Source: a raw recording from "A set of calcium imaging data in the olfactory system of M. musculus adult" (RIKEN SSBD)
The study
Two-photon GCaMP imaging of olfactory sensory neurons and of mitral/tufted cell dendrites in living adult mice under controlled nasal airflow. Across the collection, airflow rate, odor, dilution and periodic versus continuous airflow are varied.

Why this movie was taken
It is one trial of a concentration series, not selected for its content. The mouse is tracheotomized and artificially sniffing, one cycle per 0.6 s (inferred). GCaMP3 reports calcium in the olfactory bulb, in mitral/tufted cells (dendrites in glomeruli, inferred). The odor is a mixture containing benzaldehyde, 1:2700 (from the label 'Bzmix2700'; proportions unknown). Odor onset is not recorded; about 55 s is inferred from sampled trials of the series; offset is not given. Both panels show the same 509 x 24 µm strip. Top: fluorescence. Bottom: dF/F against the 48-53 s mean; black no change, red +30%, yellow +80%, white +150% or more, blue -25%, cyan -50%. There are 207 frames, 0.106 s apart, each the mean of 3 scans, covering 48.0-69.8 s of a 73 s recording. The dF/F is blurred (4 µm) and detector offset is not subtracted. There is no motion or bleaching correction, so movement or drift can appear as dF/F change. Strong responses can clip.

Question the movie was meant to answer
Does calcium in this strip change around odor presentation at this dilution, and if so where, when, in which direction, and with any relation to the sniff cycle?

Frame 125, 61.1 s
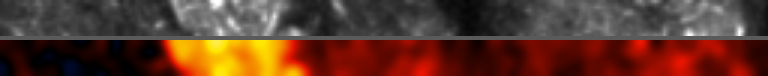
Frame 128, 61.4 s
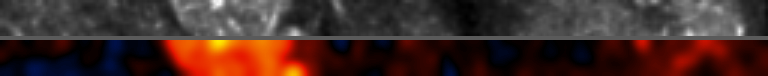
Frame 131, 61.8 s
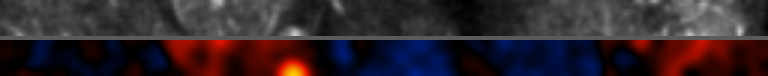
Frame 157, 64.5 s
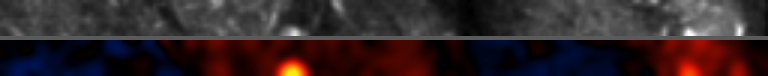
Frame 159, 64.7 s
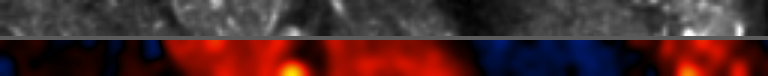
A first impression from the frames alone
Local post-odor silence: the airflow rhythm disappears in one glomerulus while it continues elsewhere. Frames: from about 61.4 s this neuropil sits near -10% and loses its 0.6 s swing until about 63.5 s, although outer-side tissue keeps cycling; small late-phase crests then return. Inference: since airflow seems to continue, either its sensory axons are left unresponsive to air or local inhibition clamps its tufts. Loss of the swing as well as the level suggests gating of input rather than subtraction of a constant.

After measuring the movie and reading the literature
One glomerulus goes silent after an odor ends
In three of three trials from one mouse, after an odor stopped, one small processing unit of the smell center lost the rhythmic signal that nasal airflow normally causes there, while neighboring units kept pulsing; why is untested.

The cause could not be tested: there is no sensory axon imaging, blank-air trial, airflow record or inhibition block here. What follows is one glomerulus in three trials of one mouse.

Many glomeruli of the mouse olfactory bulb pulse with nasal airflow even without odor. The glomerulus just beyond the dark gap (D) pulses at the artificial-sniff period of 0.6 s, is excited by odor, and then goes quiet. In this trial its sniff-locked swing falls from 0.074 to 0.015 at 61.7-63.5 s, against a pre-odor minimum of 0.062 and noise of 0.005, with the mean 14% below baseline. All 18 of 18 local blocks in D fall below half their baseline swing, against 1/30, 2/21 and 0/21 in A, B and C, so averaging within a box did not create it. A and B do dip briefly at offset (0.65x, 0.54x). The returning crests have D's own original phase.

The loss repeats in 2 of 2 other movies, where the swing falls to 0.03-0.08 of baseline and is only 0.26-0.35 at 68.6 s; in the present trial it recovers by 68 s. The weakest odor response had the shortest silence, but the two stronger trials are ordered the other way and use different odors, so dose dependence is suggested, not shown.

The first reader argued that losing swing and level together means gating. A threshold model shows that plain silence does the same. In the two strong trials the swing is gone while D's mean is still above baseline, which favors lost rhythmic input, unless slow calcium clearance explains it.

I favor temporary unresponsiveness of D's own sensory neurons (about 45%) over inhibition or after-hyperpolarization in its own mitral/tufted cells (about 33%). Lateral inhibition fits poorly here, because D recovers while B and C peak, but it remains possible in the strong trials. Against a peripheral rule, B is also strongly excited yet keeps its rhythm in the strong trials.

The nearest paper opened, PMC7198493, shows seconds-long suppression after mechanical stimulation in OMP-deficient receptor neurons; its wild-type neurons recovered swiftly. PMC8059884 links mitral/tufted suppression to reduced glutamate input. What remains new, among papers I could read, is near-loss of the airflow rhythm in one glomerulus beside others that keep it. The probable source paper was not retrievable and may plot these trials. Imaging the sensory axons and tufts of D with blank-air trials would decide.

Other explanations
1. Self-inhibition in the bulb, or after-hyperpolarization in D's own mitral/tufted cells: about 33%. For: same locality and timing. Against: nearly complete loss for seconds; not excluded.

2. Lateral inhibition from neighbors: about 14%. For: at Val 1:300 C loses its rhythm during odor (0.25x) while B and D are excited, and C rebounds as D falls silent. In both strong trials D stays silent while B, C and E are elevated, which would fit lateral inhibition. Against: at 1:2700 D recovers at 63.5-65.5 s, when C and B peak and E is still high.

3. Lingering odor holding sensory neurons in depolarization block: about 5%. Fits the above-baseline tail; harder to fit with undershoot.

4. Airflow change or artefact: about 3%. A, C and E continue; shifts are small.

Gating versus subtraction: undecided at 1:2700. A threshold model loses mean and swing together. But a low level alone need not erase rhythm: late in the main movie C sits at -0.21 with its swing at 0.129 against 0.178 at baseline.

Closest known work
Nearest: PMC7198493 (opened). In olfactory receptor neurons mechanical responses need cAMP production. In OMP-knockout neurons a puff is followed by 4.7 s of suppressed firing; in OMP-heterozygous neurons under a PDE inhibitor recovery is delayed by tens of seconds. Same: seconds-long loss of firing after activation in air-sensitive cells. Differs: mutant or drug-treated slices. It also speaks against my reading, since wild-type neurons recovered swiftly. Left as new: airflow-locked calcium nearly lost in one glomerulus after odor, in vivo, beside glomeruli that keep it.

PMC8059884 (opened): mitral/tufted suppression nearly always accompanies reduced glutamate signal. Differs: scored up to 0.5 s after odor.

PMC4585128 (opened): 30 s odor habituates glomerular odor responses for minutes, mainly peripherally. Differs: tests odor, not airflow.

PMC6397952 (opened): some mitral/tufted cells signal concentration decrements. No loss of airflow rhythm in passages read.

PMC7378796, PMC3027679, PMC3610170: opened; sniff or airflow locking, and offset responses due to sniffing; no post-odor loss of locking in passages read. PMC4219419, PMC4672005, PMC5179112, PMC8369031, PMC13116878 opened in passages; no direct match.

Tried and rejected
- Airflow stopping: A, C and E keep the rhythm.
- Motion or focus: D shift at most 0.2 displayed px (0.66 um = 3 px); axial focus not measured directly.
- Bleaching within the trial: swing and level recover in the main movie.
- Cancellation by box averaging: rejected by the local-block test.
- Change of rhythm frequency: no substitute peak.
- Three-scan averaging: 0.106 s samples resolve a 0.6 s cycle, with the same averaging before and after odor and in all regions.
- Smoothing, fixed gray contrast and excerpting: same in all regions and times; saturation at most 0.05%, no duplicate frames. Detector offset can change dF/F size but not ratios of swing within one box. The 69.8 s cut hides full recovery in two trials.
- Lateral inhibition as main cause at 1:2700.
- Changed phase of returning crests.
- Swing loss as proof of gating.
- Strict scaling with response size: the two strong trials do not follow it.

